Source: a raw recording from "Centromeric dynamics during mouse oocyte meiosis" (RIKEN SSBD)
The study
Confocal time-lapses of mouse oocytes in meiosis, on SUMO, PIAS ligases, Sgo2 and PP2A at centromeres and on centromeric cohesion.

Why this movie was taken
It is one recording of a set comparing dominant-negative PIAS tethered to kinetochores through a Rec8 fragment that is, by name, either cleavable or non-cleavable. This oocyte expresses the non-cleavable version, mNeonGreen-PIAS(dn)-Rec8f(nc)-CENP-C. Left panel: fluorescence, green for mNeonGreen on the fusion, magenta for H2B-mCherry (chromosomes), a maximum projection of 10 planes 2.6 µm apart. Right panel: transmitted light, middle plane only. 161 frames, about 5.86 min apart, 0 to 937.1 min; 0.119 µm per pixel, 30 µm field. The stage at the first frame and any treatment times are not recorded. Images are smoothed, gamma 0.8, with one fixed contrast per channel, so a weak channel can show mostly background; bleaching is uncorrected. The projection hides depth. Whole-field jumps are probably the microscope re-centring on the chromosomes. 23 frames are missing and black.
Question the movie was meant to answer (inferred from the record): when dominant-negative PIAS is tethered through the non-cleavable fragment, where and when is the fusion seen, and how do the chromosomes behave over time?

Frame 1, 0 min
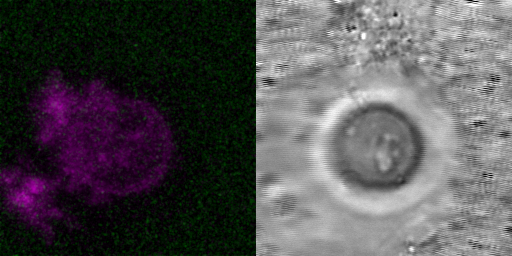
The oocyte is still in prophase I arrest, with its germinal vesicle intact. The large, smooth sphere in transmitted light, about 10 µm across, is probably the nucleolus, and H2B-mCherry marks diffuse chromatin along its rim and denser clumps to one side. This resembles the "surrounded nucleolus" state of fully grown, meiotically competent oocytes. No individual bivalents have condensed.

When arrest ends, the nuclear envelope normally breaks down, and homologous chromosomes, held together by crossovers and Rec8 cohesin, attach to a spindle through their kinetochores. At anaphase I, separase cleaves Rec8 along the arms and homologs part. Sgo2 brings PP2A to keep centromeric Rec8 dephosphorylated and uncut, so sister chromatids stay paired until meiosis II.

The experiment asks whether SUMO ligation by PIAS at centromeres affects this behaviour. The CENP-C part should anchor dominant-negative PIAS at kinetochores. Going by the construct names, the non-cleavable Rec8 linker should keep it there after separase activates, whereas a cleavable linker should release it.

The mNeonGreen fusion forms no distinct centromere foci yet, and its signal is indistinguishable from background. It may be scarce, not yet made, or too dispersed to detect, so this frame cannot show whether the kinetochore tether works.

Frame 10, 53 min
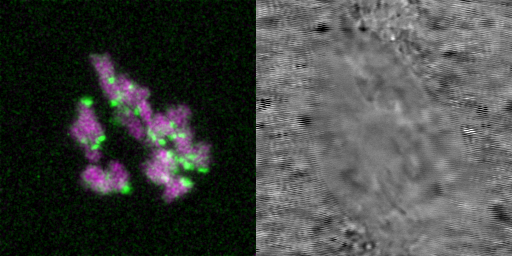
The oocyte has left prophase arrest. The germinal vesicle, still a smooth round territory about 27 µm across at 18 min, had lost that outline and its nucleolus by 23 min, and only a smaller smooth patch remained. The chromatin shell around the nucleolus collapsed into a dense mass in the same interval. This is germinal vesicle breakdown, as expected when Cdk1 rises. By 29 to 35 min the outlying chromatin had joined the main mass, and by 53 min H2B-mCherry marks thick, compact clumps in a loose arc, with most bivalents not yet separable.

The fusion appeared on chromosomes abruptly between 23 and 29 min, within one interval of breakdown, and has since brightened. Its sharpest foci lie on the chromosomes, several at chromosome ends, as expected for the end-placed centromeres of mouse chromosomes, so the CENP-C tether appears to work. It is not confined there: at 53 min a diffuse coat also covers the chromosome bodies. Envelope breakdown probably let a cytoplasmic pool reach chromatin and kinetochores, though new translation could contribute. The coat may be weaker chromatin binding by PIAS or CENP-C sequences, which is a guess. Separase should still be inactive, so the non-cleavable linker remains untested.

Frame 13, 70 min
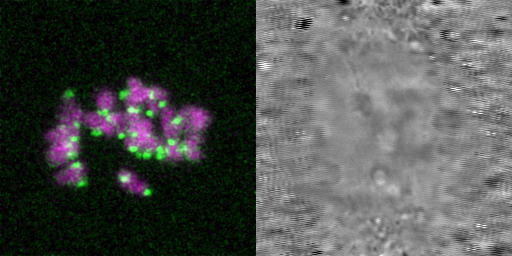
The oocyte is in early prometaphase I, and its chromosomes are separating from one another and rearranging before any alignment. The dense masses of 53 min have loosened by 70 min into smaller lobes around a chromosome-poor space. One small unit now stands alone with a fusion focus at each end, as expected of a bivalent: each focus would be one homolog's fused sister kinetochores, with crossovers and arm cohesin joining the homologs between them.

Many foci on the left-hand group and along the lower edge of the main mass face that space, though others lie within or on the far side. In other mouse oocytes, microtubules gather centrally after envelope breakdown and chromosomes spread around them, so kinetochores may be contacting such an array. Microtubules are unlabelled, and the projection could mimic this arrangement.

The foci remain discrete and chromosome-associated through these movements, strengthening the case for stable kinetochore tethering. No homolog separation is visible.

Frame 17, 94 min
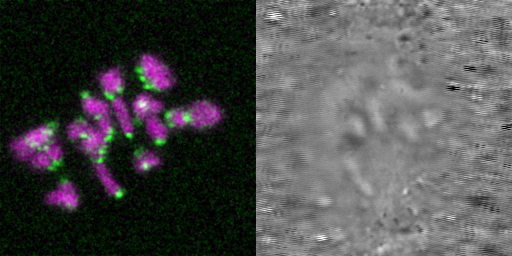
The chromosomes are resolving into individual bivalents and orienting their kinetochores, as expected in prometaphase I. At 76 min much of the chromatin was still one mass, but by 88 min it had dispersed across a wider area, and it has largely kept that layout at 94 min.

Many outer chromosomes turn their fusion foci inward and their arms outward, which strengthens the case for kinetochores engaging a central microtubule array. In other mouse oocytes, this pattern precedes alignment as a belt around the forming spindle.

Near the centre, several bivalents are slender rods sharing one slanted orientation. The lower rod, probably the isolated unit of 70 min, has gone from about 3 to 4.5 µm long. Opposing pulls on homologous kinetochores could stretch them, although rotation into the imaging plane could lengthen it too, and its upper focus is hard to separate from a neighbour's.

The fusion remains at chromosome ends, and no homologs have clearly parted, so the cleavage test is still to come.

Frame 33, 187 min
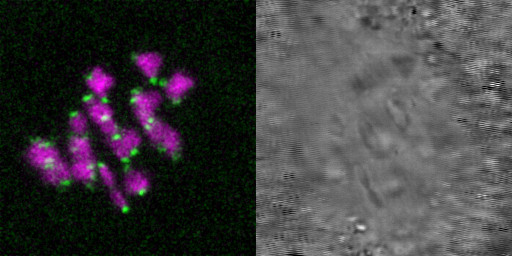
The oocyte is in mid-prometaphase I, about 160 min after envelope breakdown, and its bivalents are turning from an inward-facing arrangement toward bipolar attachment. The centromeres that faced a common centre at 94 min gradually lost that pattern. By 141 to 158 min several bivalents carried fusion foci at opposite ends, and at 187 min many lie roughly parallel. This suggests that homologous kinetochores are pulled toward opposite poles of a spindle running along that shared slant.

One slender bivalent now measures about 6 µm between its end foci and narrows near the middle, as expected where a crossover and arm cohesion resist tension. I cannot follow it reliably back to the 94 min rod.

Chromosomes clustered more tightly at 158 min, then spread again, so no stable metaphase plate has formed. In other mouse oocytes, attachments are corrected repeatedly over hours. Outlying chromosomes here may still be doing this, although projection confuses overlapping pairs.

The fusion has become more strictly centromeric. Its diffuse coat on the chromosome bodies, strong at 53 min, has faded roughly six-fold, while the foci are as bright as before. The weaker chromatin pool has thus left or bleached, and the kinetochore pool has been kept or replenished. No homologs have clearly separated, so separase-dependent cleavage remains untested.

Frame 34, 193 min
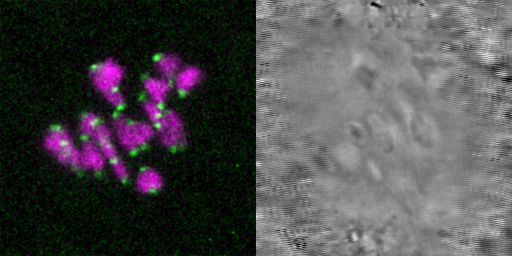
The bivalents are still being moved about in mid-prometaphase I, and they shift relative to one another within this single interval rather than settling into a plate. The slender bivalent that stood apart at 187 min appears to have slid about 3 µm along its long axis, after allowing for the group's common displacement. It now lines up with its upper-left neighbours, so one of its ends is hard to assign. A gap has opened between the upper-left chromosomes and the central mass, where a rod-shaped bivalent previously bridged them.

Movement along the shared slant supports a spindle axis in that direction: kinetochores are probably still gaining and losing microtubule pulls, as in other oocytes before stable biorientation. Rotation and overlap in projection could contribute. The isolated rounded bivalent now shows fusion foci on opposite sides, about 2.8 µm apart, consistent with two facing homologous kinetochores.

The fusion stays at centromeres throughout, and no homologs have clearly parted.

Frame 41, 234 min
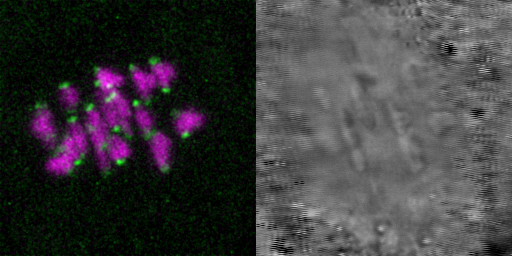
The bivalents are congressing: they are drawing into a broad, still uneven belt across the presumed spindle, as expected in late prometaphase I. The gap between the upper-left chromosomes and the central mass closed by 205 min, and the isolated rounded bivalent joined the lower edge of the group by 211 min. The group's extent along the slant has shrunk from roughly 16 to 14 µm, while its width has stayed near 20 µm.

Many bivalents now lie almost parallel, with fusion foci 3 to 4.5 µm apart at opposite ends. This supports a growing number of homolog pairs pulled toward opposite poles. Their shared axis is steeper than at 193 min, so the spindle has probably turned, or the oocyte has.

Alignment is not yet stable: a slender bivalent jutted from the lower edge at 228 min but not at 234 min, and outliers remain at both flanks. The fusion stays centromeric and no homologs have clearly parted, so arm cohesion is apparently still holding against tension.

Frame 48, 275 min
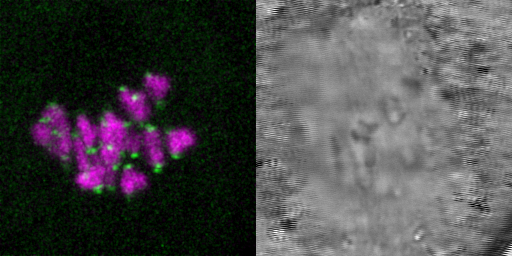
The oocyte is still in prometaphase I, and its bivalents are changing position along the presumed spindle instead of locking into a plate. Two bivalents at one edge moved away from the main group by 246 min and stayed apart at 258 min, yet each carried facing fusion foci about 3.5 to 4 µm apart. Facing, separated kinetochores suggest biorientation even away from the equator, probably with unbalanced or still-changing pulls.

At 258 min many of the remaining bivalents lay almost parallel, with a row of foci along one edge of the belt. By 275 min that order had loosened: the nearer displaced bivalent had rejoined the group in projection, while another jutted from the opposite edge. Spindle tilt could exaggerate these shifts.

The belt widened along the slant by about 2 µm at 258 min and had mostly narrowed again by 275 min. It never returned to its 193 min width, so congression appears uneven rather than lost. The fusion stays centromeric, and no homologs have clearly parted.

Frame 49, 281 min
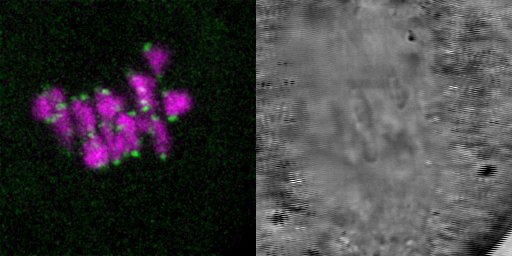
The bivalents are still in prometaphase I, and they have regained much of the parallel order that had loosened at 275 min. Many now lie along the slant, with fusion foci at upper and lower ends, as expected when homologous kinetochores are pulled toward opposite poles. The bivalent that jutted from the lower edge no longer stands apart and has probably moved back into the belt, although I cannot identify it securely within the mass.

After allowing for a roughly 3 µm common displacement, the slender right-hand bivalent slid about 1.5 µm downward, while its end foci stayed nearly 5 µm apart. Both kinetochores thus moved together without further stretch, suggesting shifting balance between opposed pulls while arm cohesion holds. The upper outlier remains off the belt with its foci about 3.5 µm apart, so alignment is incomplete.

The fusion stays centromeric, and no homologs have clearly parted.

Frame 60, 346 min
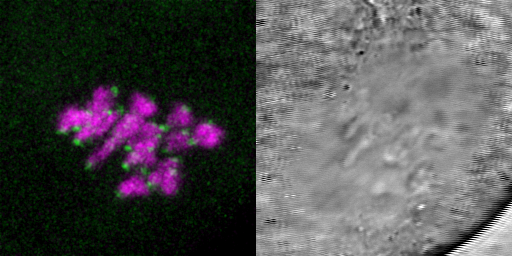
The bivalents have turned together through at least 60°, so the whole spindle, or the oocyte, has probably rotated while they remain in prometaphase I. They swung from their 281 min slant through nearly upright at 305 to 322 min; by 346 min many lie along the opposite diagonal. The transmitted-light streaks, possibly chromosomes or spindle texture, turn with them, which argues against individual chromosomes simply reshuffling.

Alignment again proved temporary. At 305 min many centromeres formed a row along the belt's upper edge, with others opposite, as in parallel biorientation. By 334 min that order had loosened, and two chromosome units still stand off the belt at 346 min.

The group now lies about 14 µm from the visible oocyte edge, versus about 21 µm at 281 min, and it closed this distance steadily. This could be early spindle relocation toward the cortex. Drift of the whole oocyte would not change the distance, but oocyte rotation or a changed focal plane could.

The fusion stays centromeric, but its foci have faded by about 40% since 193 min while H2B-mCherry has not. Bleaching or slow turnover could explain this; separase should still be off. No homologs have clearly parted, so cleavage remains untested.

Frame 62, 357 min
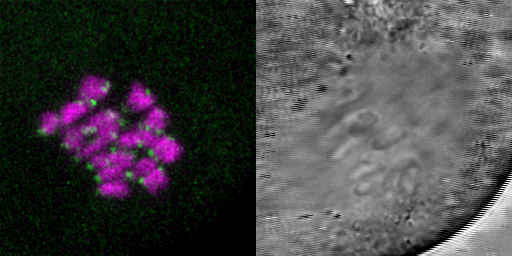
The bivalents are still being repositioned in prometaphase I, and the dense belt has opened into a looser, rounder cluster. The long, slender rod of 346 min could no longer be recognised at 351 min. By 357 min the crowded left-hand group has resolved into at least three units. Many chromosomes now look short and rounded, with gaps between them. A spindle tilting toward the optical axis would turn side-on bivalents more end-on in this way, and could explain so many changing at once. Shorter bivalents under less tension, or overlap separating, are alternatives that the projection cannot exclude.

Several bivalents at the lower left still share the diagonal, with fusion foci lined up along their outer ends, so biorientation has probably not been lost altogether. The group is no closer to the visible oocyte edge, about 14 µm away, so this interval does not strengthen the case for spindle relocation.

The fusion stays on centromeres. The scattered units are not evidence of homolog separation, since no two coherent sets move apart.

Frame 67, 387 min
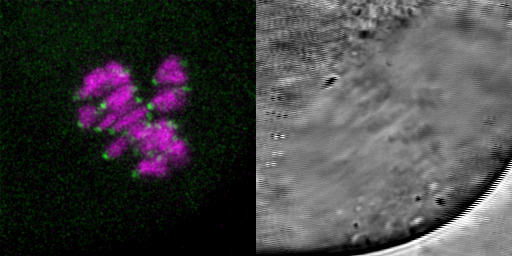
The bivalents have regained side-on, parallel order in prometaphase I, and they now form a clearer belt across the presumed spindle. Elongated units returned by 363 to 369 min, and by 387 min several slender rods lie side by side along the diagonal. Many fusion foci sit at their opposite ends, some roughly 5 to 6 µm apart. Faint transmitted-light streaks run the same way, possibly spindle texture. So quick a recovery favours a brief spindle tilt over lasting loss of tension at 357 min, although bivalents restretching could contribute.

Alignment is still incomplete. Two bivalents that touched the belt at 375 min stand off its upper-right side at 387 min. Each keeps foci at both ends, 4 to 5 µm apart, and no matching set moves the opposite way. They are therefore probably bioriented pairs displaced toward one pole, not homologs separating.

The spindle axis lies roughly parallel to the nearest oocyte edge, still about 14 µm away, so relocation gains no support. The fusion remains centromeric.

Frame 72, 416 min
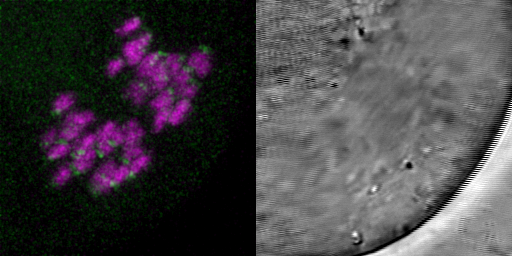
The oocyte has entered anaphase I. Homologs parted within one interval, between 410 and 416 min and about 6.5 h after envelope breakdown. Until 410 min the outlying bivalents had rejoined a broad, compact cluster without obvious splitting; by 416 min H2B-mCherry marks two groups about 11 µm apart along the former bivalent axis, each with half of the signal and no chromosome bridging the gap. Such an even, group-wide release fits APC/C activation freeing separase to cut arm Rec8. Homolog separation along this axis also supports the earlier biorientation readings.

The fusion's foci remain in both groups just after separase should have acted, as expected of a non-cleavable linker. Minutes after activation, however, even a cleavable fusion might not yet be gone, so this alone does not test the linker. Foci had already faded to about half of their 193 min brightness by 410 min, so most of their dimming preceded separase. The further drop at 416 min is matched by a similar drop in H2B-mCherry and is probably from motion or depth.

Some chromosome units look small and slender. They may be splayed arms of dyads whose sisters remain joined at centromeres, or sisters already apart; the foci cannot be paired well enough to tell. The division axis lies roughly parallel to the nearest visible edge, so no pole clearly faces it.

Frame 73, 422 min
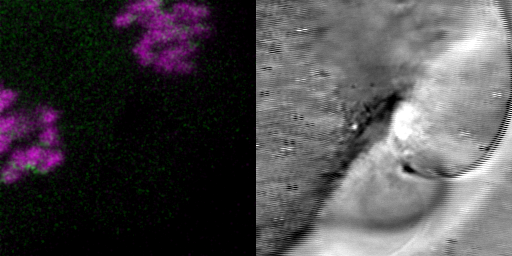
The oocyte is in late anaphase I, and cytokinesis has probably begun. The two homolog sets moved from about 11 to at least 20 µm apart within one interval, with a chromosome-free gap between them. One set runs off the field, so this is a minimum. So large a separation suggests spindle elongation as well as poleward movement, although microtubules are unlabelled.

The smooth oocyte edge of 416 min has become a deep cleft flanked by rounded lobes. Its tip points between the two chromosome sets, as expected of an actomyosin furrow positioned by the central spindle. The smaller lobe beside the cleft may be a bleb. Because the spindle lay well inside the oocyte, parallel to this edge, an unusually large polar body is possible. In other mouse oocytes, however, the spindle moves a further 8-9 µm toward the cortex after anaphase onset, and this can make up for failed earlier relocation (PMC6168559). Both cells extend beyond the field, so their sizes cannot be judged.

Individual dyads are now crowded and blurred. Clear fusion foci persist mainly in the lower-left set; in the other the signal is faint. Retention after separase activation is therefore only partly supported, since focus, motion or bleaching could hide foci.

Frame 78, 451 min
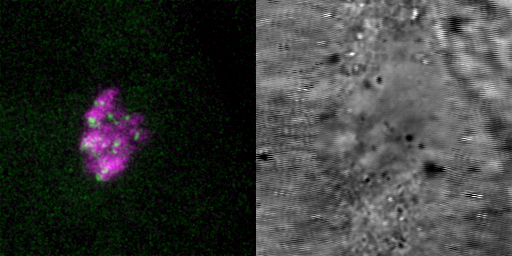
The oocyte has passed from late anaphase into probable telophase I. At 428 min the lower-left homolog set still shows parallel, rod-like arms, with several fusion foci toward its poleward side, as expected when centromeres lead. The sets were at least 27 µm apart by 433 min, before the other left the field. By 451 min the set still in view, almost certainly the same one, has packed into a mass about 8 by 11 µm.

The cleft became a boundary crossing the field between the sets by 433 to 439 min. Cytokinesis has probably cut deeply between two cells, though neither their sizes nor abscission can be judged.

Fusion foci largely regained their brightness at 428 min, dimmed again when the set lay at the field edge at 433 to 439 min, and by 451 min about twenty are visible at their pre-anaphase level. This flicker suggests that the anaphase dimming came mainly from movement, depth or position in the field, not lasting loss, so some fusion remains at centromeres 35 min after separase activation; renewed loading is another possibility. Crowding hides whether sister centromeres remain paired.

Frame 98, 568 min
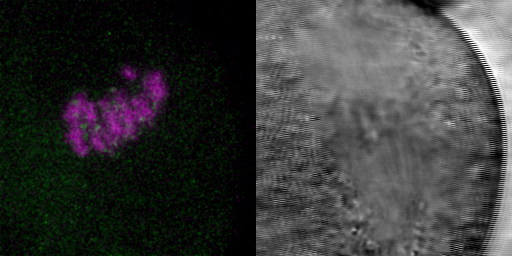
The oocyte has gone from telophase I through an interkinesis-like pause into meiosis II, without forming a visible nucleus. The set stayed packed through 492 min, its chromosomes merged into one mass. This is about 80 min after homologs parted, close to the timing of telophase and interkinesis in other mouse oocytes, where chromosomes partly decondense (PMC6680117). While packed, the fusion also spread as a haze over the whole chromatin mass, strongest at 469 to 492 min and gone by 504 min. Equally bright H2B at other times carries no such haze, so it is probably not bleed-through, though blurred foci in a crowded mass contribute. It may be temporary chromatin binding while Cdk1 is low, which is a guess.

The set opened by 510 min into a loose band about 15 µm long. At 533 min the chromosomes were already separate, slender units, one about 8 µm from the centre and carrying a fusion focus, as in the poleward excursions of prometaphase II. By 568 min they form an uneven belt, about 13 by 7 µm, with faint transmitted-light streaks across it, suggesting a new spindle. One small unit off the belt holds about 2.6% of the set's H2B, half of an average dyad's share, and could be a lone chromatid or the smallest dyad.

From 504 min only weak foci remain. Bleaching, depth, turnover or gradual loss could each contribute. A second chromatin mass at the field edge from 539 to 551 min is probably the other homolog set.

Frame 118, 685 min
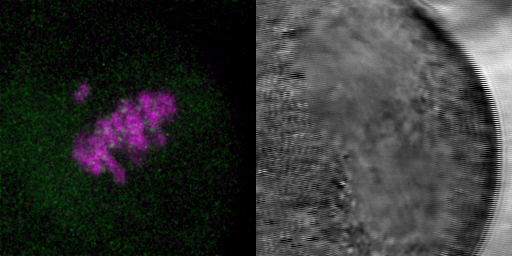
The oocyte is holding its chromosomes on a metaphase II-like spindle. For nearly two hours they stay in one belt, about 13-14 by 5-8 µm, without splitting into two sets. This fits the arrest in which, in other mouse oocytes, Emi2 restrains APC/C, although no chemical or fertilisation state is recorded. Up to 644 min, faint streaks and smooth zones flank the belt, roughly across its long axis, supporting the spindle interpretation.

Alignment remains dynamic. The small unit of 568 min was no longer separate by 586 min, and others jutted from the belt at 603 to 615 min. The belt was tidiest at 644 min; by 668 min a unit jutted from one side. At 685 min a rod projects there, while a small unit lies about 7 µm off the belt's midline on the opposite, presumably poleward, side. It holds about 2.7% of the set's H2B. One of 20 average dyads should hold about 5%, as isolated bivalents did in meiosis I, and a chromatid about 2.5%. A single chromatid after cohesion loss is therefore likelier than an average misattached dyad, though the smallest dyad would be about as faint.

Weak fusion foci persist on the belt, supporting some centromeric fusion about 4.5 h after anaphase I, but sister pairing remains unresolved.

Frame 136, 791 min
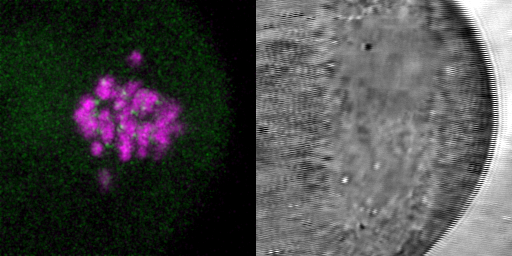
The oocyte remains in a metaphase II-like state, but its chromosomes no longer hold a narrow belt. The belt was still recognisable at 703 min. By 738 min it had opened into a broad cluster, and at 791 min this is about 13 by 11 µm, without two sets separating as in anaphase II. In other mouse oocytes, metaphase II chromosomes keep stable positions close to the equator (PMC6680117), so this restlessness is unusual.

On the left, several chromosomes surround a gap with fusion foci facing inward, as expected when a plate tilts toward an end-on view. However, smooth, spindle-like zones still lie above and below the cluster in transmitted light, so real loss of alignment probably contributes.

Small units repeatedly leave the group on both presumed poleward sides. One stood below it at 691 min and one above at 703 min. At 738 to 744 min two stood off at once, about 6 and 11 µm from the centre, and the farther one carried a fusion focus; it was gone by 750 min. At 791 min two lie about 7 µm away on opposite sides. Each holds only about 1-3% of the set's H2B, against 5% for an average dyad. Two so faint at once are hard to explain as the smallest dyad alone, which moderately favours single chromatids freed by lost centromeric cohesion.

Distinct fusion foci persist over six hours after anaphase I, though amounts cannot be judged.

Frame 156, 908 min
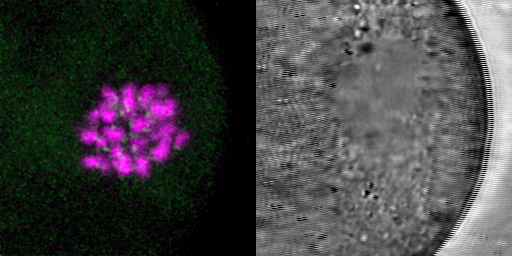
The oocyte still holds its chromosomes in a metaphase II-like state, with no division into two sets, so APC/C probably remains restrained. Two small units still stood off one side at 820 min, but none was separate at 826 to 832 min. They may have rejoined the group, so even if they are single chromatids they are not permanently lost from the spindle; overlap or depth could also hide them. A unit stood about 6 µm off again at 879 min, with about 2.4% of the set's H2B, again about half an average dyad's share.

The chromosomes keep shifting. They drew closer by 849 min, with parallel rods on the left, then loosened by 867 min, when one unit jutted from the lower edge. At 908 min they form a rounder rosette, about 13 by 11 µm, with several rods pointing outward and weak fusion foci mostly among their inner ends. This resembles a plate seen nearly end-on. The smooth zone remains above and over the upper cluster, while the region below is now granular, so a spindle tilting out of plane is plausible. Lasting misalignment remains possible.

Centromeric fusion is still detectable over eight hours after anaphase I. Foci cannot be paired, so sister cohesion remains unresolved.

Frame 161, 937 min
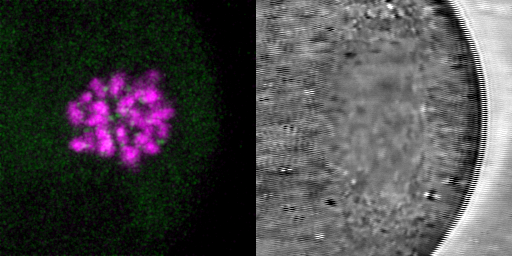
The oocyte ends the recording still in a metaphase II-like state, with its chromosomes in one group and no anaphase II, about 8.7 h after homologs parted. This is consistent with sustained restraint of APC/C.

Small rearrangements continue inside a rosette of about 12.5 by 11.5 µm. The faint unit at its right edge was still distinguishable at 920 min but had merged with the group by 931 min, in projection at least. The organelle-poor zone extended downward between 914 and 931 min, and it now surrounds the cluster and reaches beyond it above and below. The spindle has probably shifted or tilted relative to the imaged plane. The zone's oval shape makes an oblique view likelier than a fully end-on plate, and imperfect alignment remains possible.

Fusion foci persist, mostly among inner chromosome ends, and are no dimmer than they were at 568 to 685 min. Continued loss is therefore not evident, although H2B-mCherry brightened too, which points to better imaging depth. Some PIAS(dn) is still at centromeres, but this oocyte alone cannot show whether the linker kept it there or new fusion arrived. Homologs separated despite it; whether sister centromeres stayed cohesive remains unresolved without pairable foci.

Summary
In meiosis I, bivalents are held by crossovers and Rec8 cohesin against opposing kinetochore pulls until separase cuts arm Rec8. Here the oocyte began with an intact germinal vesicle, which lost its outline and nucleolus at 18-23 min. Fusion foci appeared on chromosomes by 29 min, with a diffuse coat on the chromosome bodies that faded by about 190 min. Bivalents spread with many centromeres facing inward (94 min), then turned until many had foci at opposite ends (141-187 min). For nearly four more hours they aligned, loosened and turned together; the belt narrowed unevenly without a lasting plate. Homologs parted abruptly and evenly between 410 and 416 min, as expected when APC/C activation frees separase. The two sets reached at least 20 µm apart by 422 min, while a deep furrow cut between them. The set still in view packed together (451-492 min), separated into units by 533 min and formed a metaphase II-like belt by 568 min. It later became a broad rosette, shedding small units on the way, and had not divided by 937 min. The spindle was unlabelled, so spindle stages are inferred.

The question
This movie answers partly. No fusion foci are detectable at 0-23 min. From 29 min they mark centromeric chromosome ends. They fade to about half between 193 and 410 min, before separase acts, remain after homologs part (416, 451 min), and stay weak but detectable to 937 min. This is consistent with a linker that resists separase. It is not proof: two oocytes with the cleavable-named linker also show foci after anaphase, brightness cannot be compared between movies, and reloading could mimic retention. Chromosomes biorient, separate as homologs and hold a metaphase II-like state without anaphase II. Small units with about half an average dyad's H2B suggest that some sisters came apart, but paired foci are needed to show it. Whether PIAS(dn) or the linker causes any of this needs quantified cleavable and untethered controls.

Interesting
1. The first division began deep in the cell. The chromosomes drew about 8 µm closer to the visible edge between 281 and 404 min, yet the spindle stayed parallel to it and a furrow cut deeply between the sets (422-439 min). Similar deep furrows appear in two cleavable oocytes, and spindle movement after anaphase onset can restore asymmetry (PMC6168559). Confidence is moderate for internal division and low for a large polar body. Whole-oocyte imaging with spindle and actin labels would test this.

2. Small chromosome units repeatedly left the metaphase II-like group (685-744, 791, 820, 879 min), sometimes two at once, and later merged with it. Each held about 1-3.5% of the set's H2B, where an average dyad should hold 5%. They could be chromatids freed by lost centromeric cohesion, or small misattached dyads. Confidence in chromatids is moderate; a link to the linker is not shown, as small units also leave the set in cleavable oocytes. Chromosome spreads with centromere counts, or tracking in finer z-sections, would distinguish them.

3. The fusion coated whole chromosomes twice, after envelope breakdown (peak near 53 min) and in packed chromatin after anaphase I (469-492 min). Equally bright H2B at other times carried no coat. One other non-cleavable oocyte and one cleavable oocyte show the same two waves, the later one weaker in the cleavable oocyte. Confidence is moderate that the coat is real, though blurred foci add to the second wave, and low for the cause, perhaps chromatin binding while Cdk1 is low. Photobleaching the chromosome arms, and a fusion lacking the CENP-C part, would test it.

